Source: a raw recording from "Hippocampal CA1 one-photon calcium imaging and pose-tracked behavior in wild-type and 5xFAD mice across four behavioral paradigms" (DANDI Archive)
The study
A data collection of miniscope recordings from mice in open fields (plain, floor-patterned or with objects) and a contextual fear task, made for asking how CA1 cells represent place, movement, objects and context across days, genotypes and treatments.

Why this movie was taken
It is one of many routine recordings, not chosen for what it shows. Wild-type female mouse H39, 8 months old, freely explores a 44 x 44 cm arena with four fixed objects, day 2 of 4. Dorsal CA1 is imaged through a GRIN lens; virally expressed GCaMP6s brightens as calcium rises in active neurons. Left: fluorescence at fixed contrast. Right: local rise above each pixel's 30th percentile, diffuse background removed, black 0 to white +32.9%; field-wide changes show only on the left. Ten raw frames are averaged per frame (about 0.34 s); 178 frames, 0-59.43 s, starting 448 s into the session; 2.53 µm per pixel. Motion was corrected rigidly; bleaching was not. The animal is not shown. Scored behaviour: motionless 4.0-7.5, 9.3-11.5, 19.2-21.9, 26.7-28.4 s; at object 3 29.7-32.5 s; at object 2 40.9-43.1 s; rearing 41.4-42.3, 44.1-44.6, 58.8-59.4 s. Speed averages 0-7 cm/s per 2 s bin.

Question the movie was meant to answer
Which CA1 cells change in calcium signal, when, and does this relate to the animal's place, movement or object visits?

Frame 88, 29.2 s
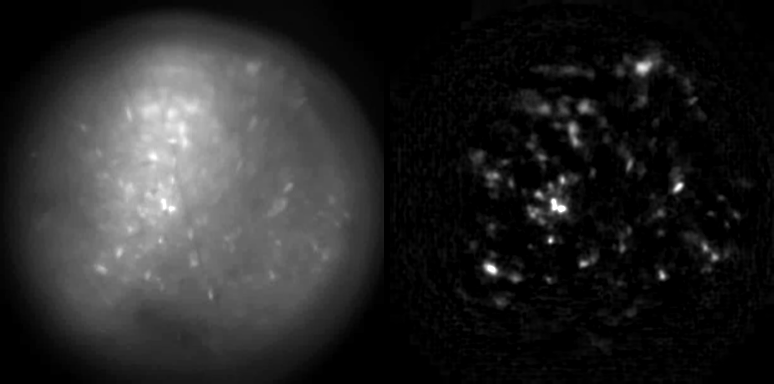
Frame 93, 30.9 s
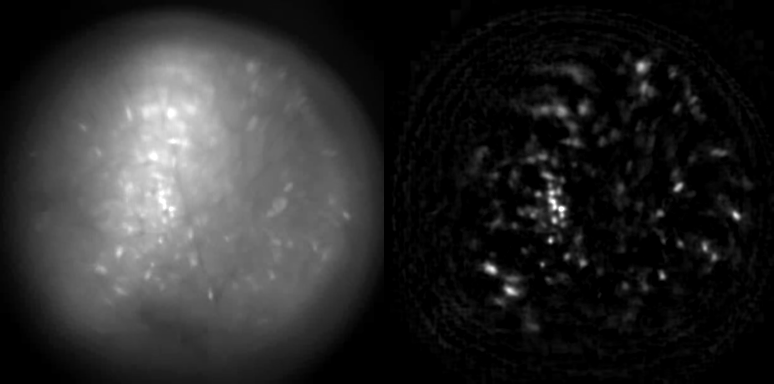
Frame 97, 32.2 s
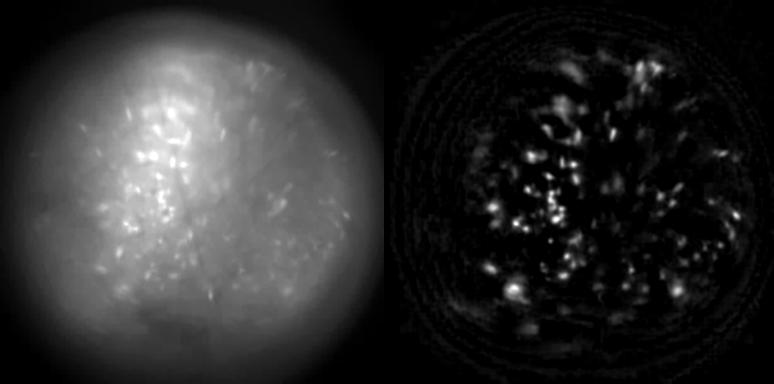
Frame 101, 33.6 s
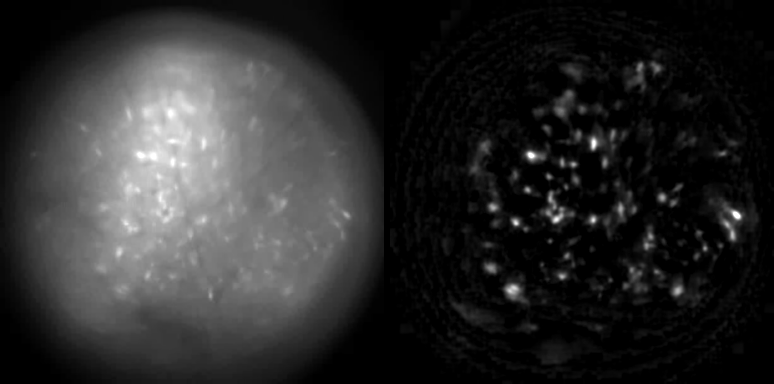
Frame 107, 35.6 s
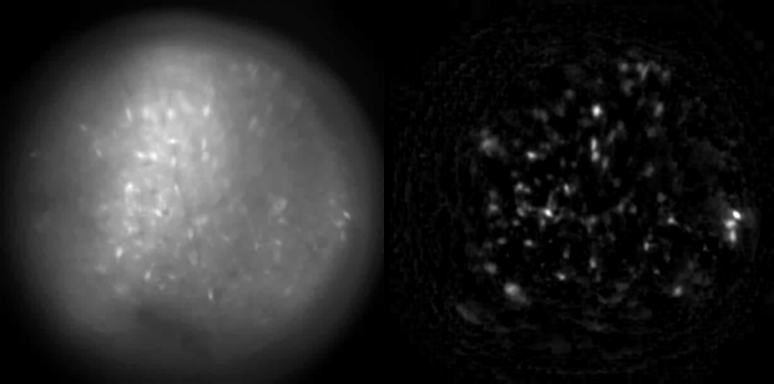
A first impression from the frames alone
Twice, a compact bright burst is followed by a column or ring of small spots around the same place. Seen: two adjoining bright spots at 29.2 s become a column of many small spots by 30.6-30.9 s, which evolves until about 33.9 s. From 43.3 s a single compact cell at nearly the same place is intense. By 47.7-49.0 s it is replaced by a rosette of small spots around a dark centre, which persists to 50.7 s. The notes describe the row and the rosette separately and do not link them as a repeated motif. The delay differs (about 1.5 s, then about 4-5 s) and the behaviour differs (object 3 visit; wall after a centre crossing). Known: a CAG promoter is not restricted to neurons. Inference: the spots could be neighbouring pyramidal cells sharing drive, a branching interneuron, astrocyte processes responding after a strong neuronal burst, cells around a penetrating vessel, or a defocused ring from one source.

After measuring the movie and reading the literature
Neighbour cells light up after one cell, twice
In a mouse's hippocampus the same cell flared twice in a minute and more neighbours than expected lit up seconds later, but they were mostly different cells and nothing unusual followed its three flares two days later, so a lasting link is not supported, and whether the neighbours shared an input or fired independently is untested.

The first reader linked two displays near the middle of the field: a bright pair followed by a column of spots (29-34 s), and a lone bright cell followed by a rosette (43-51 s). Both are there, in 2 of 2 large bursts of one cell. The lone cell and the right-hand member of the pair are the same source, C, within 1 px. C is not replaced; it fades while forming the ring's lower edge. Motion, focus, a single-source ring and background subtraction do not explain the spots.

The evidence against a lasting link to C comes first. A cell at the same position on day 4 burst three times, and its neighbours behaved at chance: 19 active in total against 17.3 expected, where a day-2-sized effect would give about 40. That match is by position only and the mouse barely moved that day. On day 2, 3 of 10 event-2 sites were shared with event 1, no more than between other windows (p = 0.19). The delays differed, and part of the patch was active before the first burst.

The day-2 excess is nevertheless real as a count. After the two bursts 14 and 8 neighbours became active, against 7.8 and 4.2 when trains are shuffled only among nearby sites. The site was chosen by eye, so the p values (0.007 and 0.047) are nominal, and the second episode is unremarkable against other times at the same place (p = 0.24). Large bursts in this movie also have more active neighbours in general, both after (z = 3.0) and before (z = 2.3). With a wider background the excess leans to after (z = 2.4). One other movie leans the same way, two show little and two lean the opposite way, so no rule of burst then neighbours is supported across six movies.

What the spots are is partly shown. Their widths, rise times and decays match other events in the field, and several also fire without C. They are most likely separate CA1 neurons; cell type was not tested. The static dark pore beside C lies in the event-1 column, while the rosette's centre is an ordinary gap.

Whether the neighbours coincided by chance or shared input, tuning or stray light cannot be separated in 60 s of ten-frame averages without arena position. The nearest known work finds no clustering of place or object tuning among neighbouring CA1 cells and warns of bleed-through (PMC12933062). Only the description of two local episodes is left as new. The dataset record does not mention it, and no paper for the dataset was found. The full session at full frame rate with the deposited traces would settle it.

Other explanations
1. C, or bursts in general, trigger neighbours (0.04). For: burst then spots, 2 of 2; after-minus-before excess here with one background (z = 2.4) but not the other (z = 0.3); same direction in 1 of 5 other movies, other3 = rec_16239928 (z = 1.6 to 2.5). Event-shuffle counts also show after-excess in other2 = rec_16239940 (4.10 v 3.50 ± 0.19) and other3 (1.79 v 1.35 ± 0.15) without before-excess. Against: near zero in rec_16240100 and, with the site shuffle, in rec_16239940 (z = 0.3 to 1.0); reversed in rec_16239998 (z = -1.4 to -3.1) and rec_16239970 (-1.8 to -2.6); delays of 1-2 and 4-6 s; P2 active before C; day 4 0 of 3. No consistent order in time across movies.
2. Astrocyte processes (0.02). For: the CAG promoter is not neuron-specific (record; established knowledge). Against: soma-sized spots with the same kinetics as other events, and independent histories. Untested by histology.
3. Branches of one interneuron (<0.01). Against: spots rise at different times with different histories.
4. Defocused ring, focus shift, motion or subtraction artefact (<0.01). Against: checks.
5. Vessel. A static dark pore lies at (165,212), 11% below surround, present on day 4 too. It sits inside the lower end of the event-1 column. The rosette's gap near (168-170, 201-204) has normal baseline, 0.999-1.003. The pore shapes the picture; whether it is a vessel or an unlabelled cell is unknown.

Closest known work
Nearest: PMC12933062 (passages opened), two-photon imaging of CA1 in freely moving mice. Place cells and object-tuned cells show no more similar tuning between nearest neighbours than distant cells. It cites earlier reports of small clusters, one from one-photon rat CA1, and says bleed-through may explain some small correlations. Same: neighbouring CA1 cells, open field, objects. Different: spatial tuning, not seconds-scale order after a burst. Left as new: only the description of two local episodes around one cell.
PMC5911487 (passages opened): stimulating one pyramidal cell in V1 significantly activated under 0.75% of cells within about 200 µm (an earlier study reported 2.1%). Different: cortex, causal test.
PMC7754708 (passages opened): stimulating CA1 place cells gave few responsive non-targeted place cells (1.05 v 13.71 targeted) and suppressed others. Different: ensembles, virtual reality.
PMC10327443 (opened by keyword): only a reference-list passage returned, so not used.

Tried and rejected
First script failed on an import, redone in a check. Rejected: motion or focus, subtraction artefact, single-source ring, dark vessel at the rosette's centre, a lasting rule tied to cell C. Corrected after re-checking: the earlier draft called the general local excess slight and symmetric; it is z = 3.0-4.3 after bursts here, and its order in time depends on the background used and changes sign between movies. Event shuffles break up repeated onsets of one cell, so site-train shuffles were used in checks. The injection test in a check shows sensitivity to half a follower per burst for the event shuffle only. The raw data were averaged ten frames at a time (0.34 s), compressed with loss and cut to 60 s: order within 0.34 s is lost, and one-photon images add light from different depths, so bleed-through between neighbours stays possible. Averaging cannot make delays of 1-6 s.

